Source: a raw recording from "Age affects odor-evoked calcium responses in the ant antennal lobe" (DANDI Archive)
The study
The authors image calcium in the antennal lobe of living clonal raider ants (Ooceraea biroi) to ask whether odour coding differs between young, nurse-like workers (about two weeks old) and older, forager-like workers (about two months old). Ants received five general odorants or two alarm pheromones, at 3% or 48% in paraffin oil, or the oil alone.

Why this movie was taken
It is one of many recordings, a solvent control from a 61-day-old worker on a 3% odour day. GCaMP6s in Orco-positive olfactory sensory neurons reports calcium in their axons in the glomeruli (two-photon, right lobe; up lateral, right anterior, though the picture may be rotated or mirrored). Top row: mean of 4 planes 25-70 µm deep; bottom row: 85-130 µm. Left: fluorescence, with separate contrast for each row. Right: dF/F against the first 3 volumes (dark grey no change, brighter a rise, black a fall). 40 volumes 1.21 s apart, 0-47.18 s; 0.385 µm pixels. Paraffin oil was triggered from 2.4 to 7.4 s. Only 8 of 33 planes are used, so some glomeruli are missed. Planes were aligned in x and y only; depth shifts can give flicker or mottling, and bleaching slow dimming.

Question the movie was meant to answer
Does glomerular calcium change when the solvent alone is delivered and, if so, where and when, or does it stay at baseline?

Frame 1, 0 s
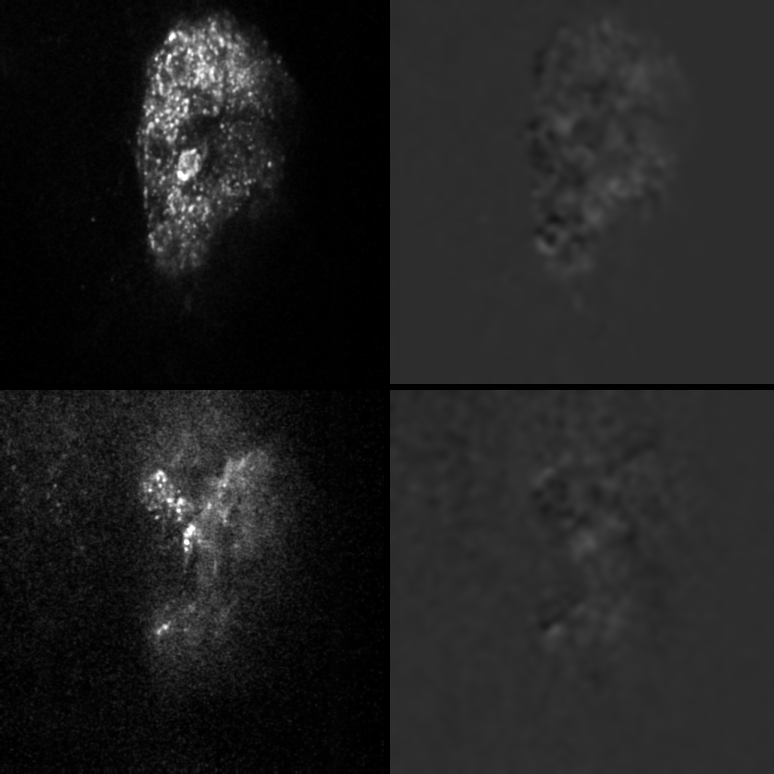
The antennal lobe is at rest, with odour receptor axons carrying their standing GCaMP6s signal before paraffin oil is triggered at 2.4 s. Olfactory sensory neurons in the antenna pair an odorant receptor with the co-receptor Orco, and their axons run through the antennal nerve to end in glomeruli. In insects generally, neurons expressing the same receptor converge on one glomerulus; firing opens presynaptic calcium channels, so a rise there reports input to projection neurons and local interneurons. The clonal raider ant has about 500 glomeruli.

In the shallower planes, the axon terminals pack the lobe with bright puncta, and one central glomerulus stands out with a strong rim. That could mean denser axons, more GCaMP or higher resting calcium; raw fluorescence cannot say which. Deeper, the labelled axons are sparser, forming beaded clusters and a branching strand, probably fibre bundles entering or crossing the lobe.

The dF/F shows only faint, paired light and dark patches, as slight tissue shifts would give, and no glomerulus-shaped rise. This volume is part of its own baseline, so near-zero is expected. The test is whether solvent, or the airflow change delivering it, drives any glomerulus beyond this background.

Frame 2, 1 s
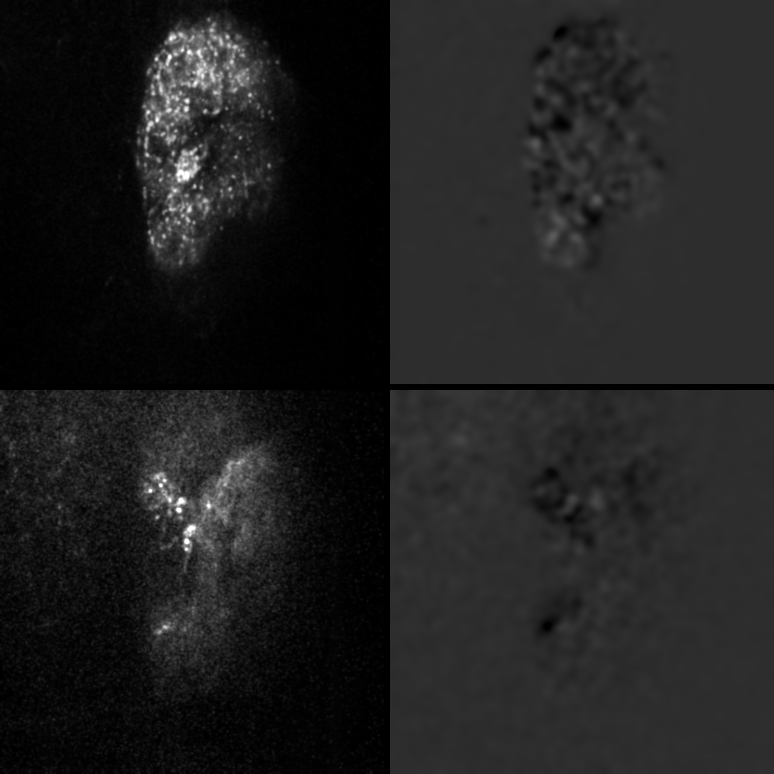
The antennal lobe is still unstimulated, and its receptor axons show no convincing calcium event. Between these two volumes the dF/F mottling strengthens: many small dark patches appear through most of the shallow lobe, while one end brightens slightly. Neurons sharing a receptor would be expected to raise calcium across a whole glomerulus, whereas these patches are smaller, mixed in sign and scattered.

The tissue has probably moved slightly in depth, perhaps from hemolymph pulsation or muscle activity. In the raw signal, the prominent central glomerulus changes from a rim to a filled cluster of puncta, and the deeper beads and strand also change in outline, as if a different slice of the same axons were being sampled. Whether its rim is visible therefore seems to depend on the depth sampled, so two volumes cannot yet say how its terminals are arranged.

Spontaneous firing could contribute, but it cannot be separated from movement here. This pre-solvent flicker sets the level a real response must exceed, in both size and persistence.

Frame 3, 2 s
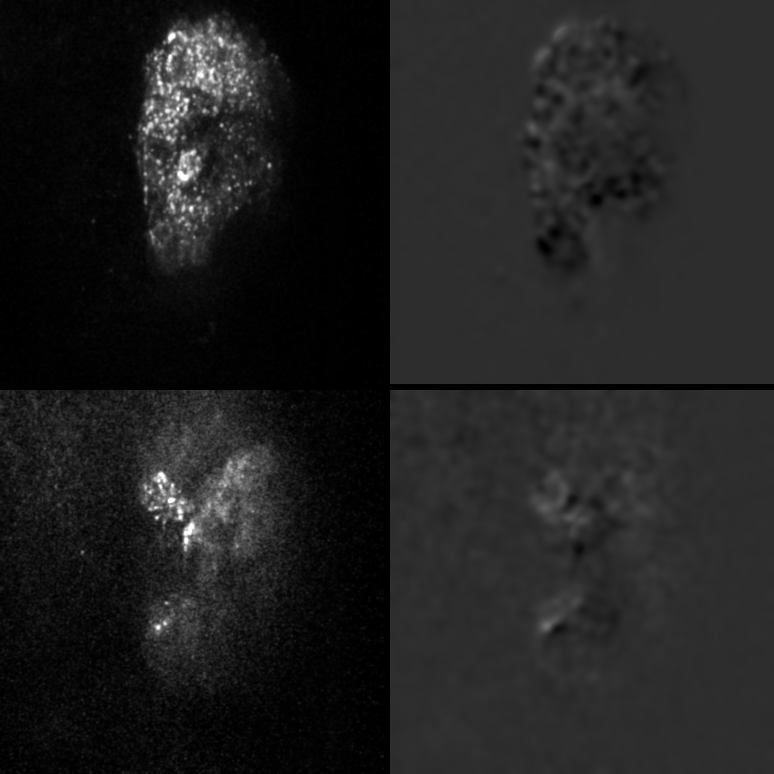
The receptor axons still show no convincing response. This volume falls almost at the valve trigger, so paraffin oil has probably had little or no time to reach the antenna. The dF/F pattern partly reverses: the end of the shallow lobe that had brightened is now dark, while the opposite margin and the deeper axons go from mostly dark to partly bright. The beaded cluster and the deep branch each swing from roughly 10% below baseline to 10% above. Some reversal is built in, because these three volumes form the baseline and their deviations must nearly cancel.

A small depth shift or tilt of the brain explains this better than calcium entry. The central glomerulus shows its rim again, and a rounded, faintly labelled region appears more clearly around the lower deep beads. The rim's return suggests a real arrangement seen only at some depths, perhaps terminals concentrated in the glomerulus's outer layer, as in honeybees [PMC4148592]. Local spontaneous activity cannot be excluded.

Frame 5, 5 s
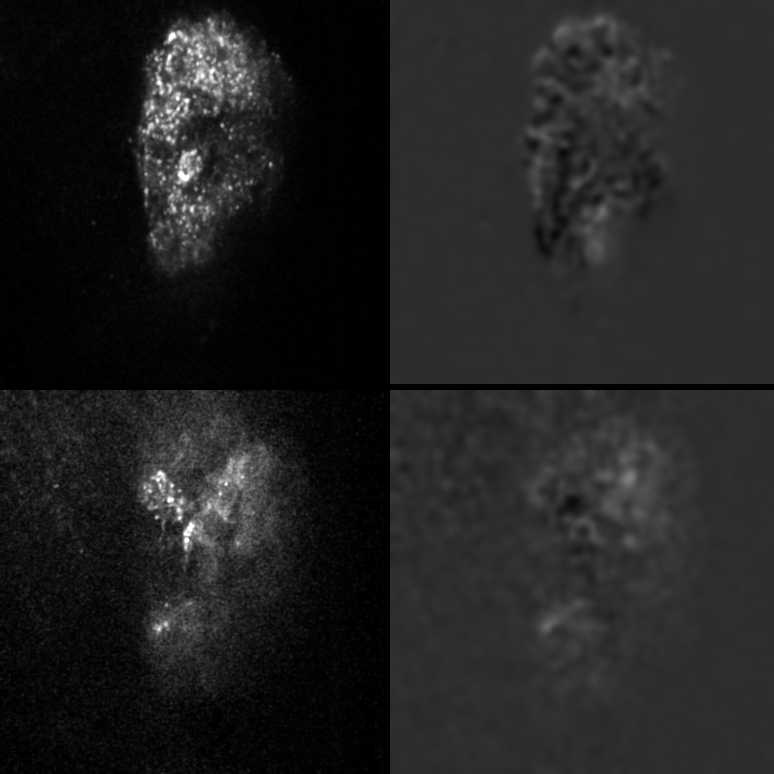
With the paraffin oil valve open for about 2.4 s, the receptor axons give a weak, ambiguous calcium signal. Two areas brighten stepwise over these two volumes: a small rounded patch at the tapered end of the shallow lobe, to about 15%, and the deep branch beyond the beaded cluster, where a compact spot reaches about 35% within a more diffuse rise. That timing could fit solvent or airflow reaching the antenna, since GCaMP6s rises within a few hundred milliseconds and clean air alone drives many honeybee glomeruli [PMC8691435].

Tissue displacement is still the likelier cause. The shallow patch lies beside a strip that stays dark. The branch was already climbing between 1 and 2 s, before solvent could act, and it shows additional distinct puncta in the raw signal, as if more of its axons had moved into the sampled planes. The streak near the lower deep beads fades and returns, so it is flicker. The prominent central glomerulus shows no coherent rise. A real response should persist and then decay after the valve closes.

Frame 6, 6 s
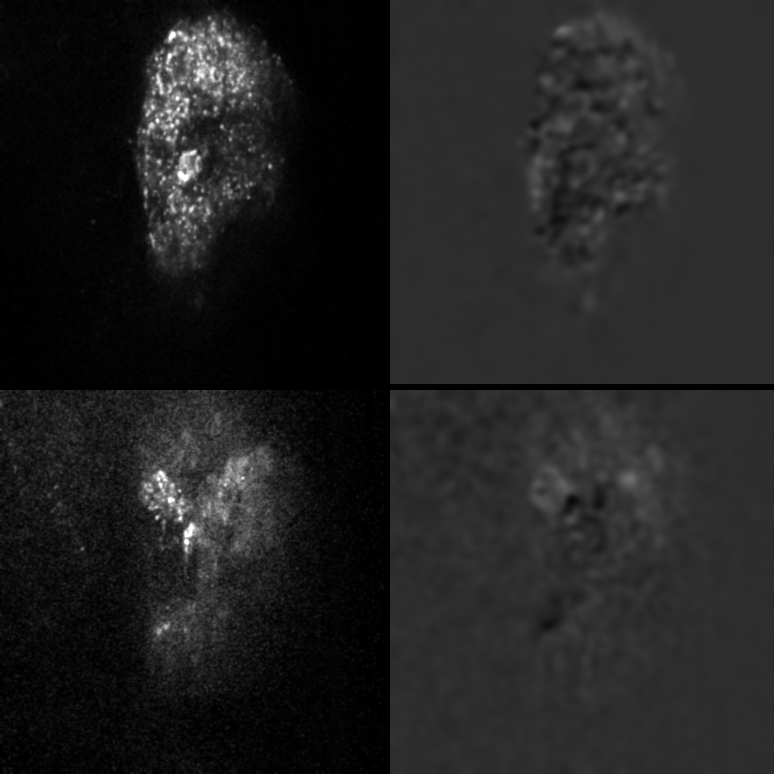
With the paraffin oil valve still open, most of the change in the receptor axons recedes, but one candidate holds. The rounded patch at the tapered end of the shallow lobe falls by about half, into mixed light and dark mottling. GCaMP6s decay or early adaptation could do that within a volume, but the whole shallow lobe now looks much as it did in the first volume, so tissue returning in depth fits better.

The deeper axons also shift: the streak by the lower beads flips from bright to dark, and the diffuse rise along the branch shrinks. Its compact spot, however, stays nearly 30% above baseline, so it is the strongest candidate for calcium entry driven by solvent or airflow, though it was already rising before the valve opened. The beaded cluster brightens modestly across most of its outline, which is more glomerulus-like, but its inner edge borders a persistent dark patch, as displaced axons would produce. The prominent central glomerulus still shows no coherent rise.

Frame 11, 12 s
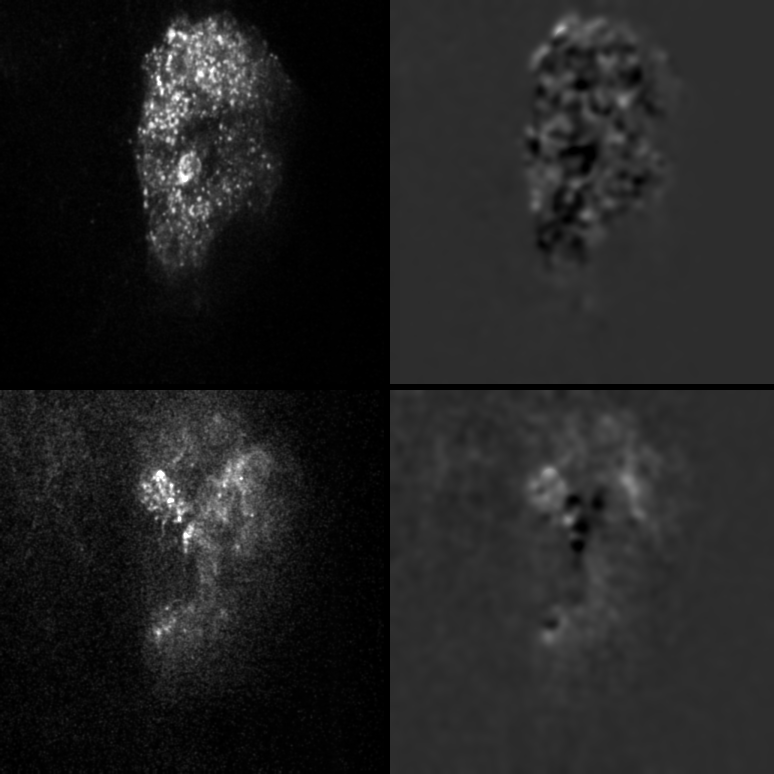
No receptor axons show a rise that starts with the solvent and decays after the valve closes at 7.4 s. The compact spot on the deep branch stays about 30-40% above baseline through closure, without decaying. It could be sustained calcium entry, but it fits axons that have shifted into the planes at least as well. The beaded deep cluster loses most of its dF/F rise at 7 s, then brightens to about 25% by 12 s while the junction beside it darkens, so the lobe has probably moved in depth.

The shallow lobe also shifts sharply around closure. The edge of the blunt end brightens by almost half at 8 s, when a patch near the tapered end peaks; a smooth patch at the inner margin replaces it at 10 s, and both patches fade within about a volume. A brief offset response is possible, but tilt fits better. On the other margin, beside the central glomerulus, a fainter patch appears at 10 s and persists. The central glomerulus darkens along one arc rather than rising as a whole.

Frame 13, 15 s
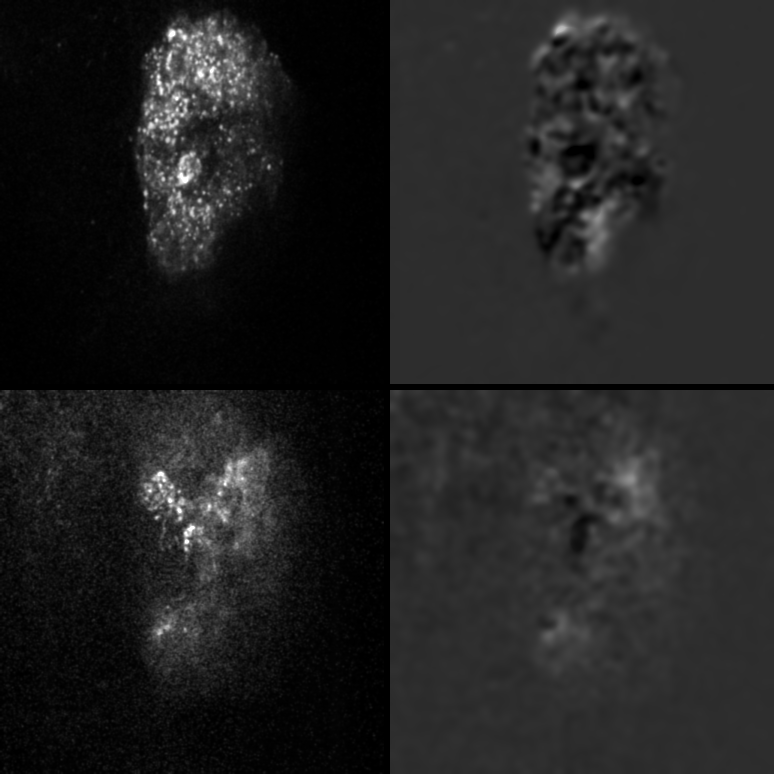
The receptor axons still give no clear solvent response, and 6-7 s after valve closure the lobe seems to keep moving. The beaded deep cluster loses most of its late dF/F rise by 13 s and fades further by 15 s. Such a decline could be decaying calcium, but the dark junction beside it also weakens at 13 s, as expected if displaced axons were partly returning.

The largest new change is in the shallow lobe: the inner margin of the tapered end brightens slightly at 13 s, then as a broad band at 15 s, while its opposite side and a neighbouring stretch of margin darken. The central glomerulus carries a dark arc facing a thin bright one, as a displaced rim would. Local tilt or deformation explains these pairings better than one glomerulus's input.

The deep branch strengthens to about 44% and broadens, so its rise has now lasted since the valve was open. A response to solvent alone would be expected to wane by now. Its upper arm also changes outline in raw fluorescence, so sustained calcium entry cannot be separated from axons entering the planes.

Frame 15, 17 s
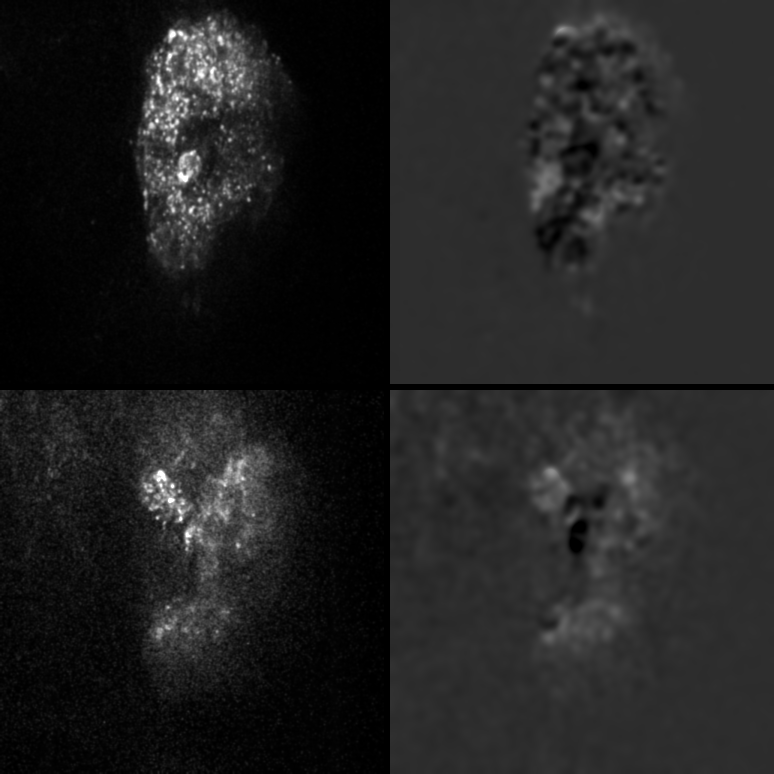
The receptor axons are now about 9 s past valve closure, and the lobe still appears to be shifting in depth rather than answering solvent. The beaded deep cluster regains its dF/F rise at 16 s and keeps it at 17 s, while the junction beside it turns strongly dark and loses beads in the raw signal. The same opposed pairing appeared around 10-12 s, so repeated displacement, perhaps from muscle or hemolymph movement, explains it better than calcium entry into the cluster.

Other axons fit this reading: more puncta and a wider, diffuse patch appear around the lower deep beads, and the faint strand beyond the shallow lobe's tapered end, glimpsed from 6 to 12 s, returns at 17 s. The tapered-end band mostly fades by 16 s. The deep branch loses its diffuse surround, but its compact spot stays about a third above baseline, so this candidate survives the shift.

The patch at the shallow margin near the central glomerulus, present since 10 s, strengthens to about 30% and is now glomerulus-sized. Spontaneous activity is possible there, but its start after valve closure argues against a direct solvent response.

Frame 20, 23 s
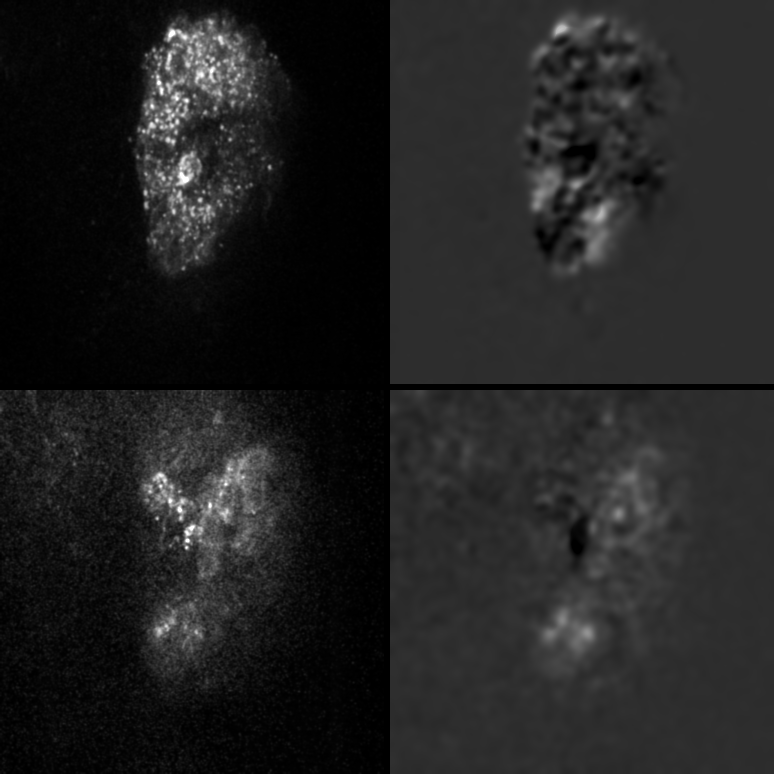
The receptor axons still give no sign of answering solvent, now about 16 s after valve closure. The lobe changes little until about 22 s, then seems to shift again within one volume. At 23 s the inner margin of the shallow tapered end brightens as a band while the neighbouring margin darkens, and the beaded deep cluster, after slowly fading, drops to or below baseline. The same combination appeared at 15 s, so the brain is probably revisiting a similar position or tilt; coordinated spontaneous firing would not readily explain these opposed changes.

The compact spot on the deep branch holds at about 30% throughout, while its diffuse surround fades and partly returns and a second small spot appears farther along, toward the junction. The lower deep beads tighten from a diffuse patch into a compact, brighter group from about 21 s, which could be local calcium entry or axons moving into the planes.

The shallow margin patch near the central glomerulus persists throughout, beside equally persistent dark tissue, suggesting slow drift more than spontaneous activity.

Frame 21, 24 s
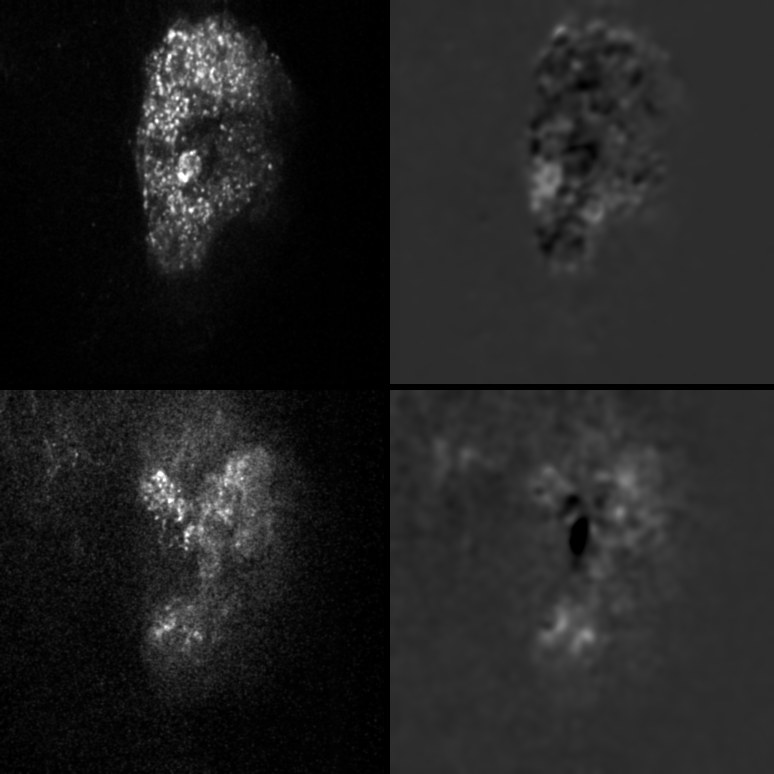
The receptor axons still show no solvent response nearly 17 s after valve closure; the lobe appears to be moving back from the position it reached at 23 s. The band along the inner margin of the shallow tapered end disappears within one volume, faster than GCaMP6s would usually clear a strong calcium rise, and much of the shallow mottling softens with it. Deeper, the beaded cluster regains a weak, patchy rise and more filled puncta while the junction stays strongly dark, and faint puncta sharpen well outside the main cluster, as if a different slice of axons were being sampled.

Three places outlast this shift. The shallow margin patch near the central glomerulus becomes a more even, rounded rise, the lower deep beads stay above baseline, though slightly dimmer, and both spots on the deep branch remain. Their persistence leaves slow spontaneous calcium possible, but the shallow patch began only after the valve closed, so solvent is an unlikely cause there.

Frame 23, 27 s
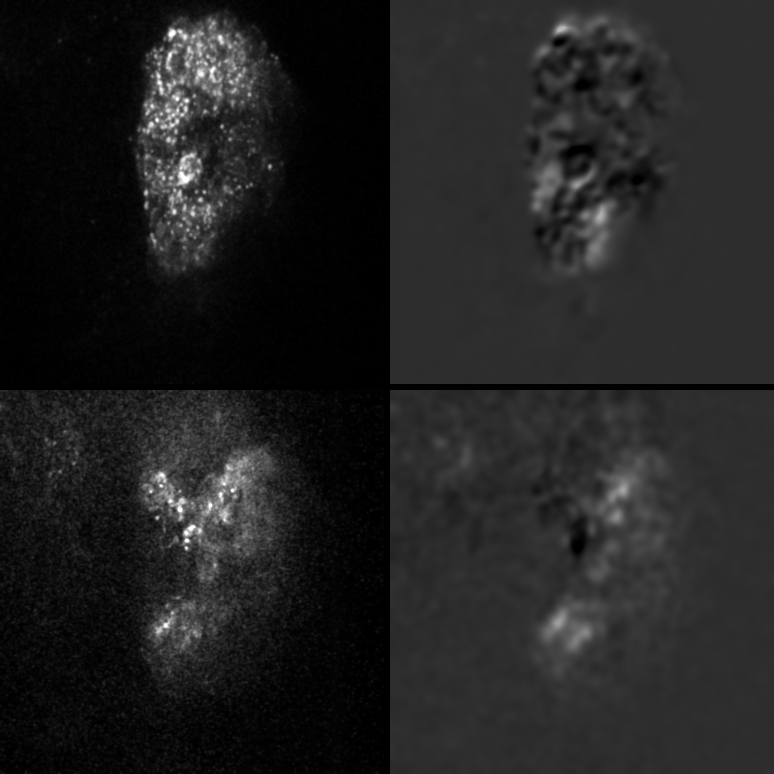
The receptor axons still show no solvent response, and the lobe appears to have swung back to the position seen at 15 and 23 s. By 25 s the inner margin of the shallow tapered end brightens again while the neighbouring margin darkens, and both deepen by 27 s; at the same time the beaded deep cluster drops below baseline and breaks into fewer, sharper beads. The return at 24 s was therefore only a brief reversal. On the central glomerulus the dark arc deepens again and the bright arc facing it becomes more conspicuous, as a displaced rim would produce, not calcium entering all its terminals.

The deep branch gains a new bright stretch about 5 µm along from its original spot, toward the junction, and the two join into a narrow streak with more distinct beads in the raw signal. Axons entering the planes would do this; local calcium entry remains possible. The shallow margin patch persists but narrows and dims slightly. The lower deep beads stay raised through both positions, merging into an oblique patch, so slow spontaneous calcium remains possible there, though drift could also do this.

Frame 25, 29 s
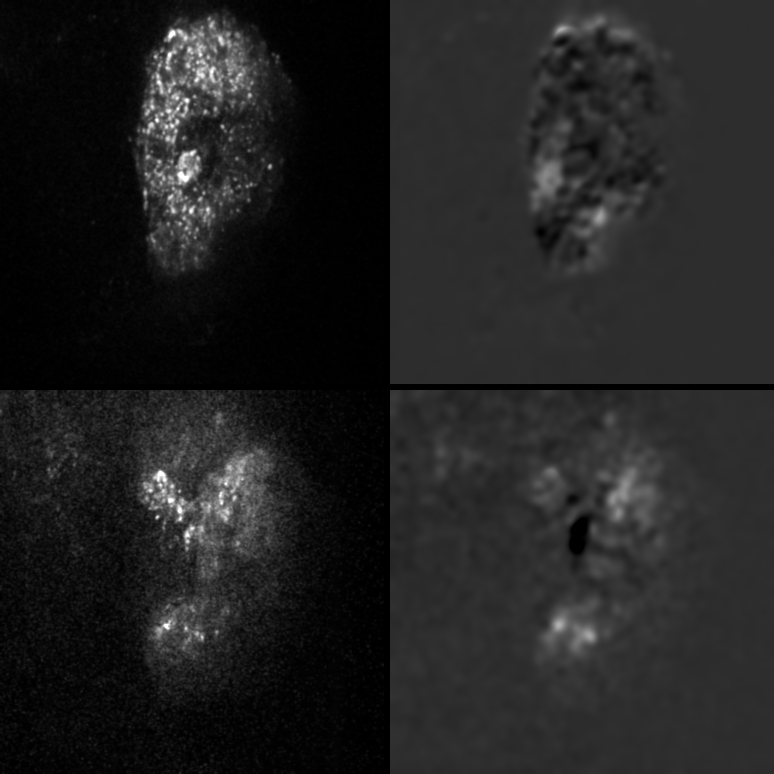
The receptor axons still show no solvent response nearly 22 s after valve closure, and the lobe appears to be swinging back from its 27 s position. The band along the inner margin of the shallow tapered end shrinks over two volumes to a small spot, and the opposed arcs on the central glomerulus largely fade, as expected if its rim is moving back into register. Deeper, the beaded cluster regains a weak rise at 28 s and holds it, while the junction darkens further and loses bright beads in the raw signal, the same opposed pairing seen around 10-12 and 16-17 s.

Three places stay raised through the swing: the shallow margin patch, which becomes rounder and brighter by 29 s, the lower deep beads, now split into distinct puncta, and the branch, which broadens. Slow spontaneous calcium remains possible in all three, but gradual drift could also sustain them.

